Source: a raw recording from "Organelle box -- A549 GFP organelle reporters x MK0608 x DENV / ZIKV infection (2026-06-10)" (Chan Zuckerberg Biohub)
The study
Live A549 human lung adenocarcinoma cells, each well with one GFP organelle marker and one mCherry virus reporter, are filmed in 3D with or without virus, and with MK-0608 (a chemical inhibitor that blocks viral genome replication) or its solvent DMSO. With this marker the arms are uninfected or dengue virus, each with drug or DMSO.

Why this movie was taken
It is one of 16 fields of the dengue plus 30 µM MK-0608 arm (well D1); fields of a well may overlap and are not independent replicates. Nobody chose it for what it shows. Top left: GFP-SEC61B (endoplasmic reticulum), maximum projection that may miss part of the cell depth. Top right: label-free phase, one plane. Bottom left: mCherry pAL40, a dengue infection sensor; from general knowledge, not the record, such sensors are anchored in the endoplasmic reticulum and move into the nucleus once cut by the viral protease. Bottom right: merge, GFP green, mCherry magenta. Spinning-disk confocal, 0.352 µm per pixel, gamma 0.7, fixed contrast; bright parts can saturate. Bleaching, drift and focus are uncorrected. Only four frames, at 0, 6, 12 and 18 h after the first; filming began a few hours after virus was added, dose not given. Cells can move, divide or detach unseen between frames.

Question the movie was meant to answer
With virus and drug both present, do the sensor's location, the endoplasmic reticulum and the cells change over 18 h, and how?

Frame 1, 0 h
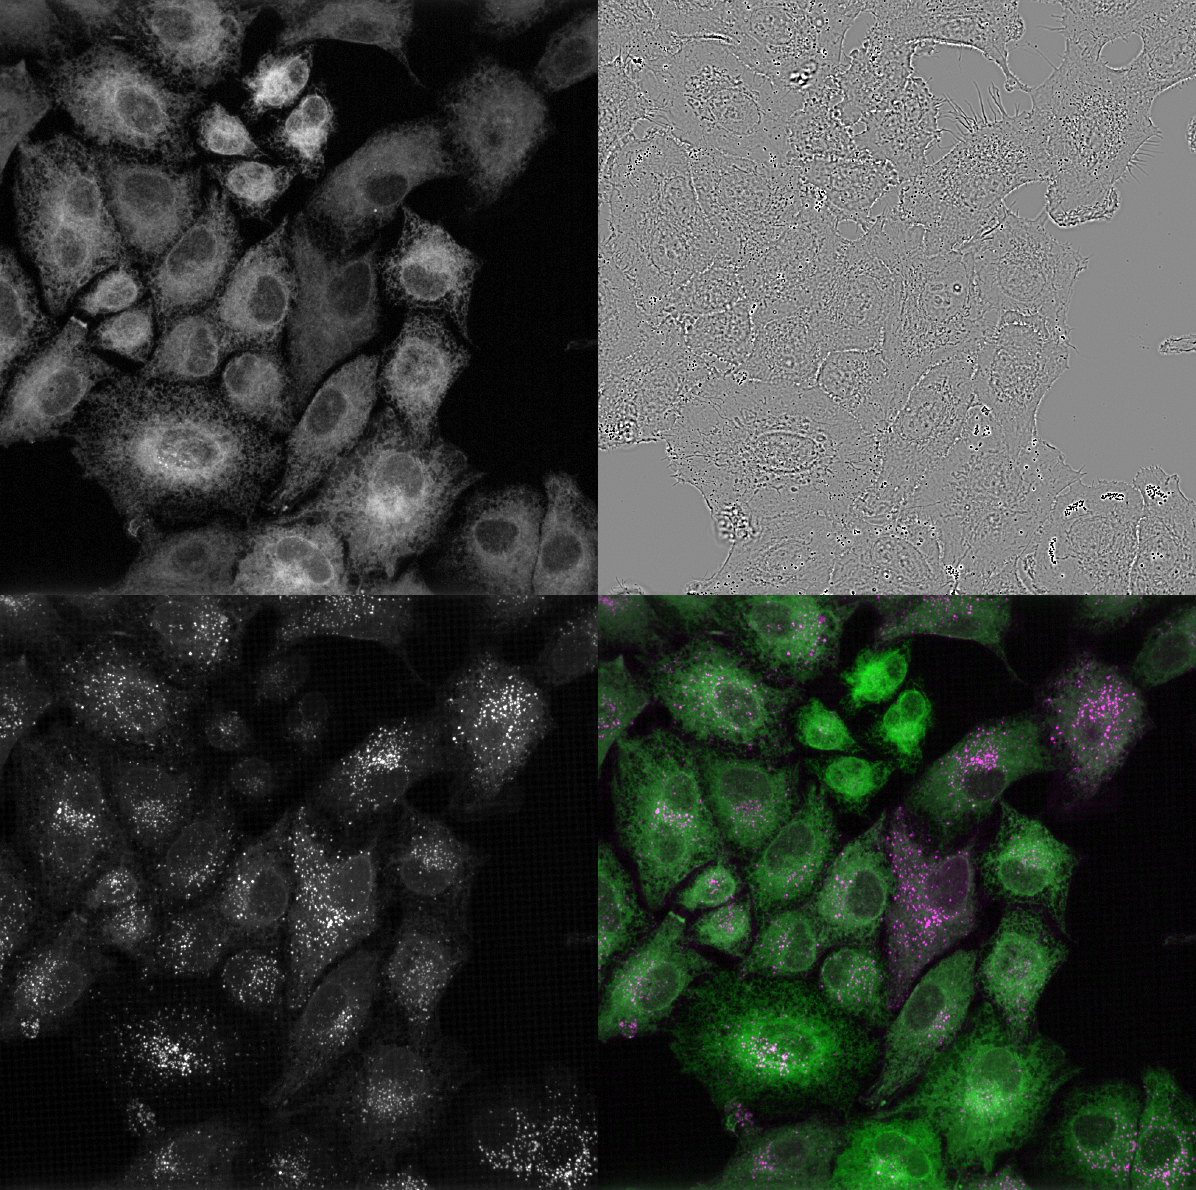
These A549 cells carry two reporters on the organelle dengue depends on. SEC61B marks the endoplasmic reticulum (ER), which is continuous with the nuclear envelope. In other work, dengue RNA is translated at the ER, its NS2B-NS3 protease cuts the viral polyprotein, and NS5 copies the genome in pockets of ER membrane. The protease should also free the sensor to enter the nucleus. MK-0608, a nucleoside analogue, blocks genome copying rather than the protease, so incoming genomes could still make a little protease; the test is whether that ever becomes enough to see.

At this point, a few hours after virus addition, no cell shows clear sensor activation: nuclei are mostly darker than the surrounding cytoplasm, with faint sensor haze and rims around some. Most sensor signal sits in puncta, often clustered beside the nucleus, probably mCherry accumulating in lysosomes or aggregates rather than a response to infection. The ER looks ordinary, a lacy network reaching the cell edges with distinct nuclear rims. Four small, compact cells have dense SEC61B and little sensor, and a small pair may be recent daughters. Most cells are flat and attached, some extending fine fibres into open space. Reporter levels vary widely, so each cell is best compared with itself.

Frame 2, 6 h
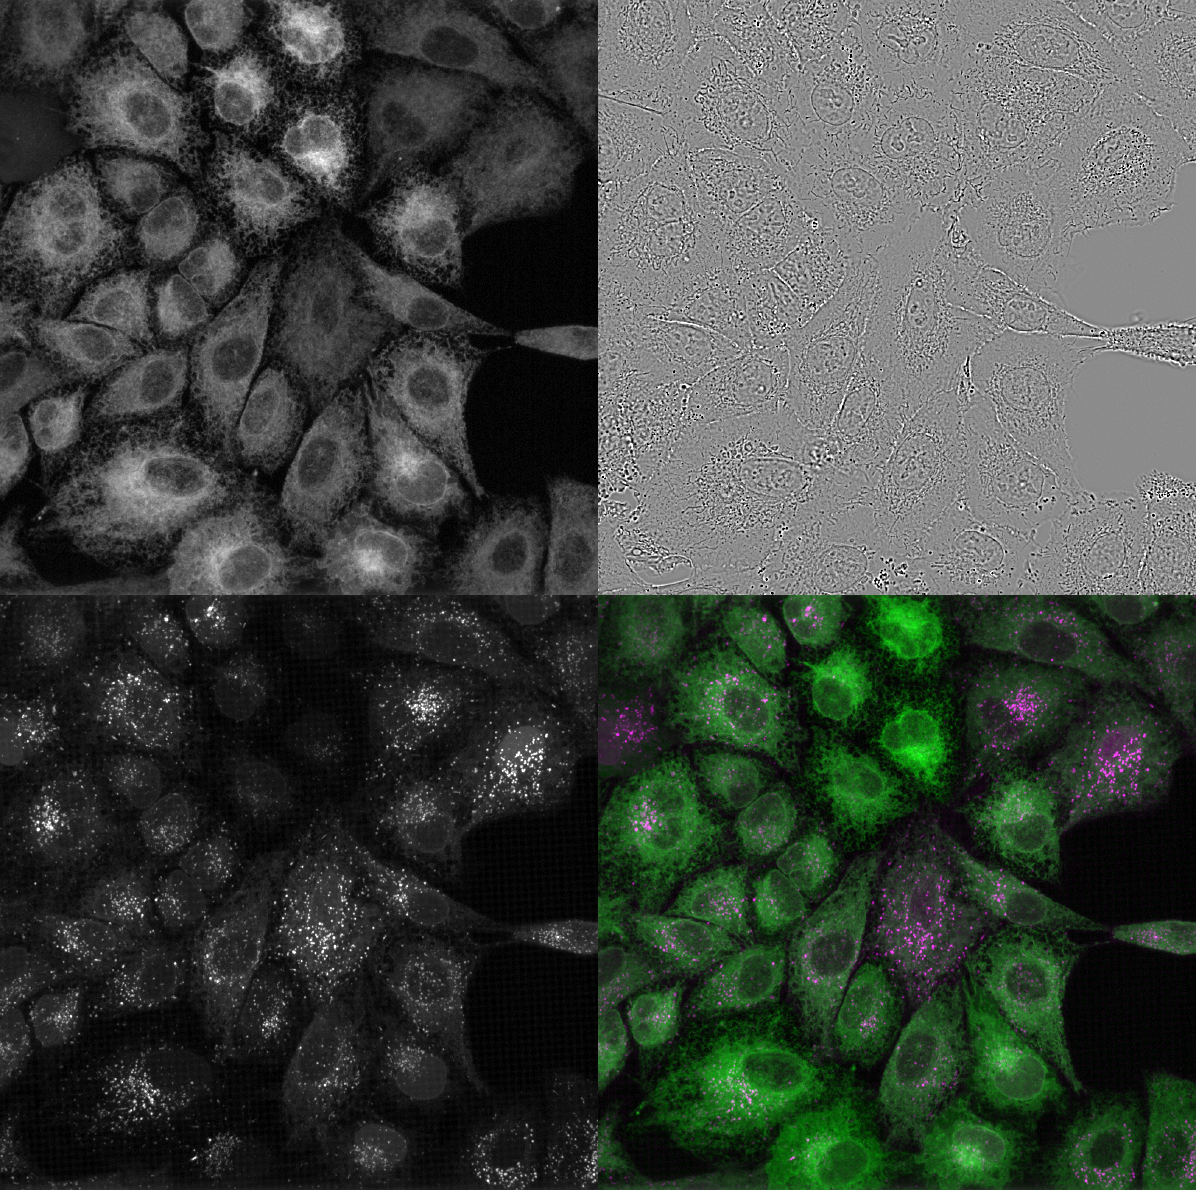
The culture looks healthy and is growing, and dengue protease activity is not widespread, but three cells are candidates for early sensor release. The clearest is the sensor-rich, punctate cell at the right, whose nucleus now stands out from its cytoplasm as a smooth haze; two neighbouring cells in the lower part of the field have fainter, smooth nuclear discs. Most other cells still hold the sensor in puncta, with nuclei no brighter than the cytoplasm. This may be early cleavage by protease made from incoming genomes. Uncut sensor in ER above or below the nucleus could look similar in projection, and faintly lit, rimmed nuclei also occur in uninfected fields, so the two lower cells remain tentative. Both have dense SEC61B beside the nucleus, but cells there already had this at 0 h, so it is not evidence of viral ER remodelling.

The four compact cells have spread, and their ER has opened into a lacy network at the edges while staying dense near the nucleus, so they were probably settling after division rather than sick. Closely apposed small pairs suggest further divisions, though none was caught. Cells have migrated into much of the open space, and the large lower cell's ER has become lopsided, probably as it repolarised.

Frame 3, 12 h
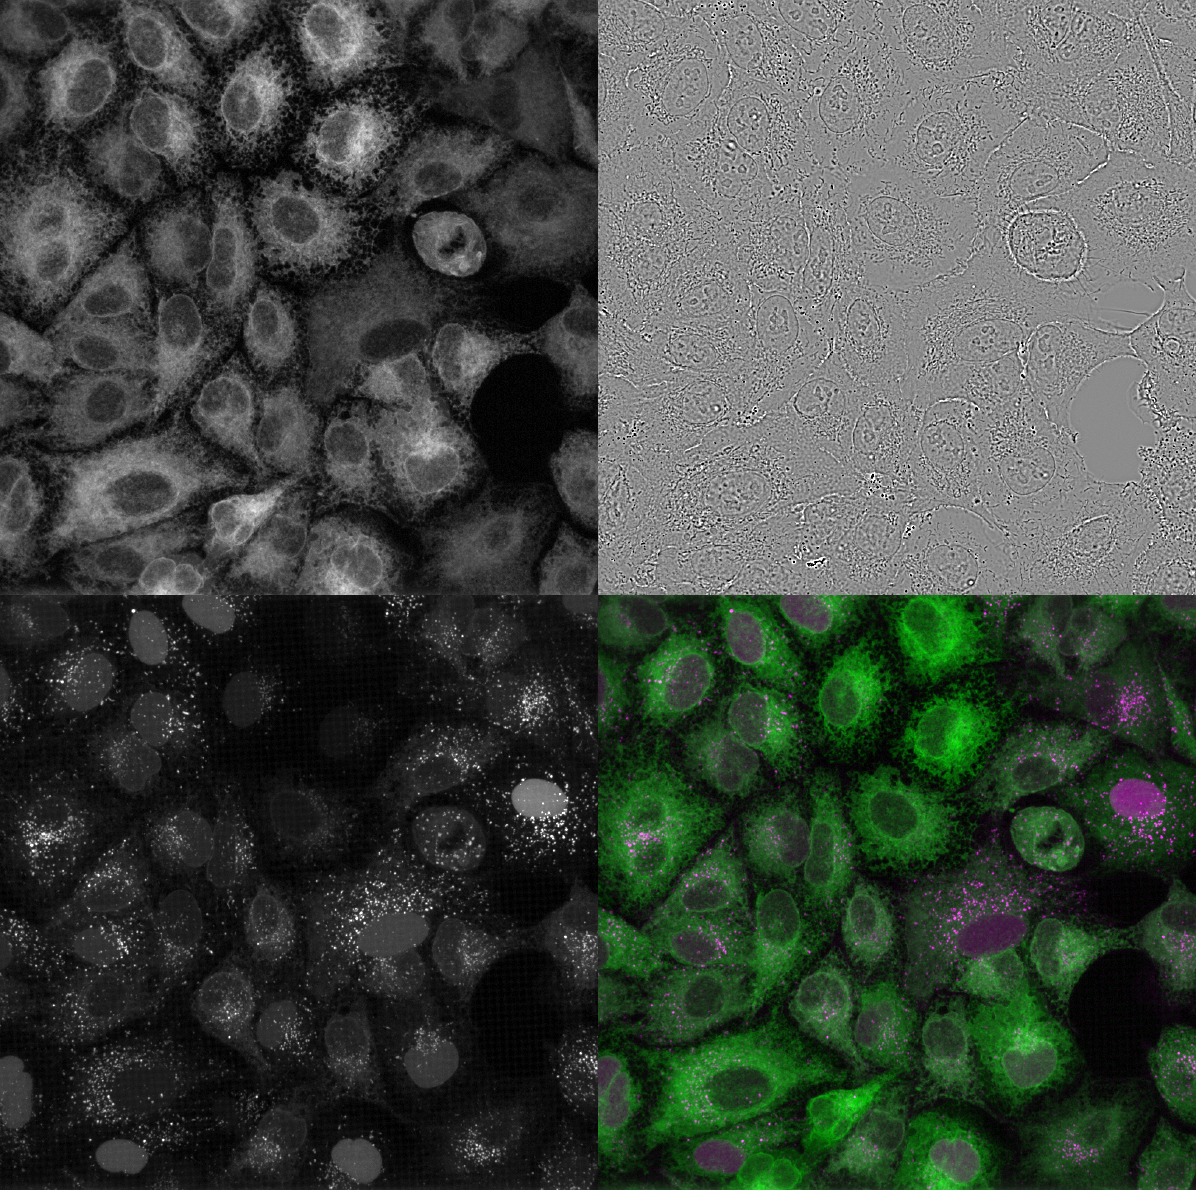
Dengue protease now appears active in a sizeable minority of cells despite MK-0608. Sensor fills about ten nuclei as clear smooth discs: strongest in the right-hand cell, clear in several upper-left cells, the two lower candidates from 6 h and the large, SEC61B-poor central cell, which had no such disc at 6 h. SEC61B stays low inside the right-hand and central nuclei, so overlying ER is an unlikely explanation. In the right-hand cell the smooth cytoplasmic haze has fallen as the nucleus filled, as expected if a diffuse ER pool is being cut and imported while the puncta stay behind; the central cell still keeps much of its haze, so its release looks incomplete.

Sampled uninfected fields, with and without drug, show no such discs at this stage, so leakage independent of virus is unlikely to explain them. The dengue plus DMSO field already has discs in nearly every cell, so the drug arm lags. Protease from incoming genomes may have accumulated slowly, or the drug may block replication incompletely. Other nuclei, including the large lower cell's, stay dark, and sensor-poor cells say little.

Responding cells keep a spread, lacy ER without obvious remodelling. One rounded cell is in mitosis, its SEC61B excluded from a bar-like chromosome plate, and cells have migrated further into the gap.

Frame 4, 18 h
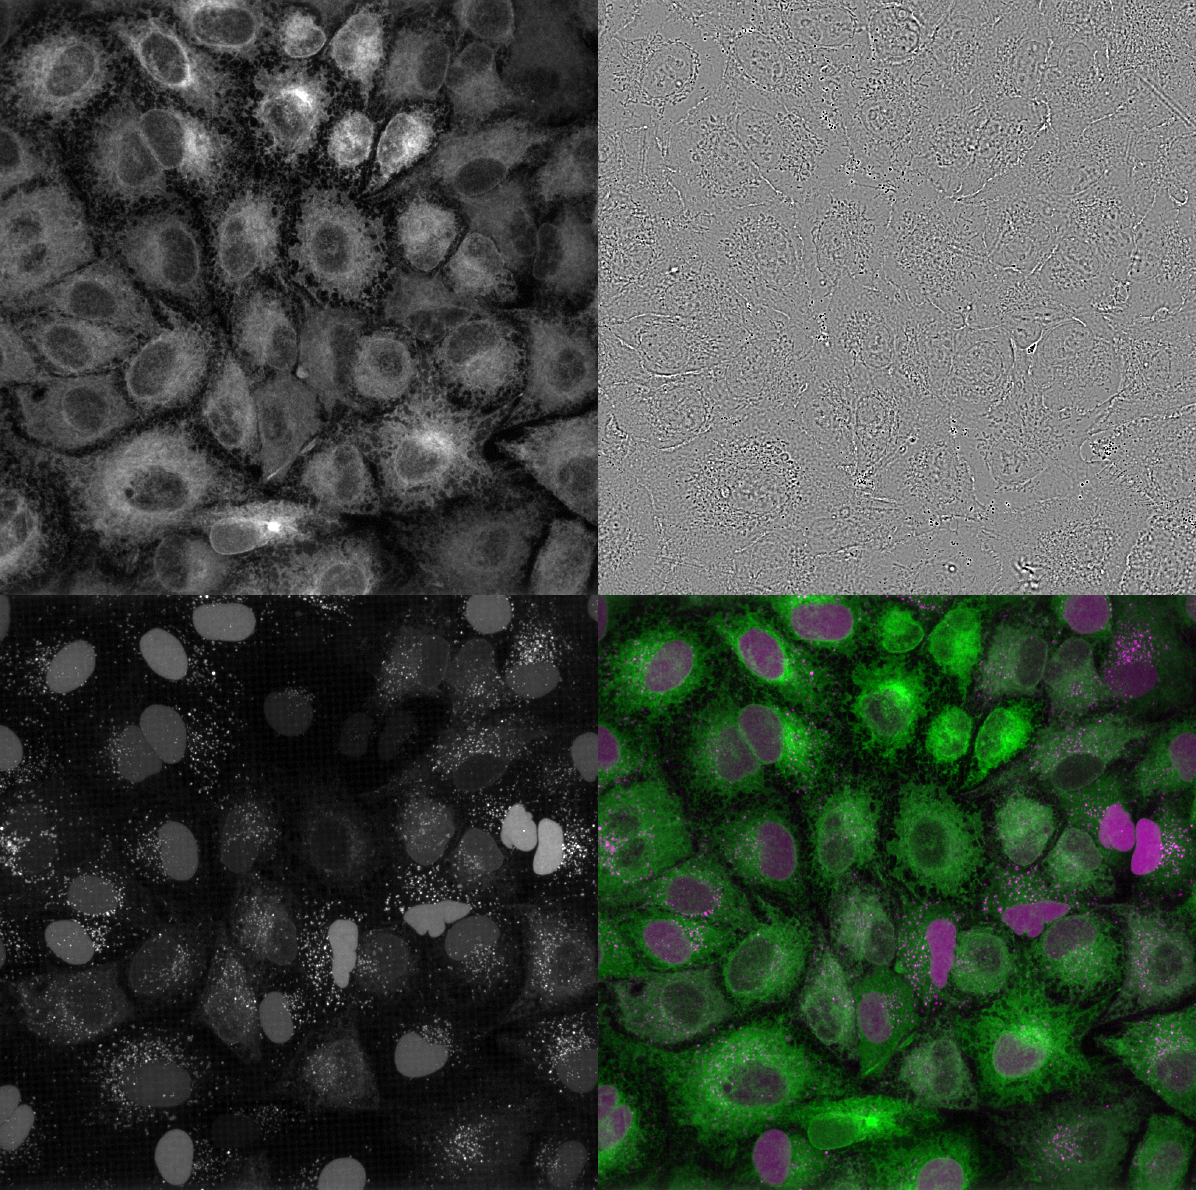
Sensor release has spread despite MK-0608: about half the cells now have nuclear discs, and those already clear at 12 h, including the upper-left group, are brighter. The smooth cytoplasmic haze has faded around responding nuclei while puncta remain, which fits cleavage of a diffuse ER pool. Sampled uninfected fields still show no comparable discs with or without drug, so virus is the likely cause. The extent resembles the dengue plus DMSO field at 6 h, roughly 12 h earlier, so release appears delayed rather than prevented. Slow cleavage by protease from incoming genomes and leaky replication both remain possible.

Responding cells apparently still divide. The bright right-hand cell has been replaced by two nuclei about 13 µm apart, and the large SEC61B-poor cell by two sensor-filled nuclei about 37 µm apart with another cell between them. Both are probably daughters that re-imported freed sensor after mitosis. The latter pair's nuclei are elongated and lobed, perhaps from recent division or crowding, though infection-related damage is possible. The mitotic cell has apparently become two spread neighbours, small SEC61B-dense pairs suggest that the compact, sensor-poor cells have divided too, and the gap has closed.

The ER stays lacy in most responders, without the dense juxtanuclear SEC61B masses that fill most cells of the DMSO field by now. One lower cell has an intense juxtanuclear SEC61B spot, but it is sensor-poor and its nucleus nearly dark, so nothing links it to infection.

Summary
These A549 cells carry an ER marker and an mCherry sensor thought to enter the nucleus when dengue protease cuts it, as shown for a similar ER-anchored reporter (PMC9640912). Blocking genome copying with MK-0608 need not stop incoming genomes from being translated into some protease.

At 0 h the sensor lay mainly in cytoplasmic puncta, with nuclei mostly dark. At 6 h the right-hand cell and, more faintly, two lower neighbours were candidates for release. By 12 h about ten nuclei, including several at the upper left, held clear sensor. By 18 h about half the cells had nuclear discs, from faint to intense, while others stayed dark. Even the large lower cell, dark at 12 h, now has a faint disc. Smooth cytoplasmic sensor faded around responding nuclei, but puncta persisted.

The ER remained mostly lacy throughout. Cells migrated and closed the gap. A mitotic cell at 12 h and later pairs indicate continued division.

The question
The sensor's location changes: nuclei mostly dark at 0 h, a few candidates at 6 h, clear discs at 12 h and many at 18 h. SEC61B stays low inside the brightest nuclei, so overlying ER is unlikely to explain them. The ER shows no consistent change that tracks with release. The cells spread, move and divide, without obvious widespread death, although detached cells could be missed.

Comparison with other wells narrows the cause. Three uninfected fields, one in DMSO and two in drug, show no comparable discs over 18 h, so release very probably depends on virus. A dengue plus DMSO field has many discs at 6 h (24 by one count, against 22 here at 18 h) and nearly all nuclei filled by 12 h. A second field of this well is similarly late. The drug therefore appears to delay release by roughly 12 h rather than prevent it, though only one well per condition was compared. Slow cleavage by protease from incoming genomes and incomplete drug action both still fit; the movie cannot separate them.

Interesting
1. The drug field at 18 h resembles the DMSO field at 6 h: sensor in nuclei, ER still lacy. In the DMSO field, dense juxtanuclear SEC61B masses then appear by 12 h, after release has begun. In other work flaviviruses concentrate the ER beside the nucleus into main replication compartments (PMC10754076). So MK-0608 may prevent this stage or only postpone it. The contrast is clear in these fields; the reason is a guess. Filming the drug arm for longer, with staining for double-stranded RNA and NS3, would test it.

2. The strongest nuclear signals arise in sensor-rich cells, and the central and right-hand cells are also SEC61B-poor, whereas the four compact cells are the reverse. Brightness may therefore reflect sensor dose as much as protease. I am fairly confident of the pattern in these cells only. Nuclear-to-total sensor ratios, with viral RNA or NS3 staining, would test this.

3. Puncta persist beside sensor-filled nuclei and also occur in uninfected cells, suggesting a pool that is not released, probably mCherry in lysosomes or aggregates. Their persistence is clear, but their identity is a guess. LAMP1 staining and blots for cut and uncut sensor, plus a cleavage-site mutant, would test both their nature and whether nuclear entry needs cutting.

4. The brightest responders have lobed or elongated nuclei at 18 h, in two probable daughter pairs. Lobed nuclei are common in the DMSO field, but some uninfected nuclei are indented too, so faulty mitosis, crowding or infection could explain them. Frequent imaging with DNA and lamin markers, compared across arms, would test it.

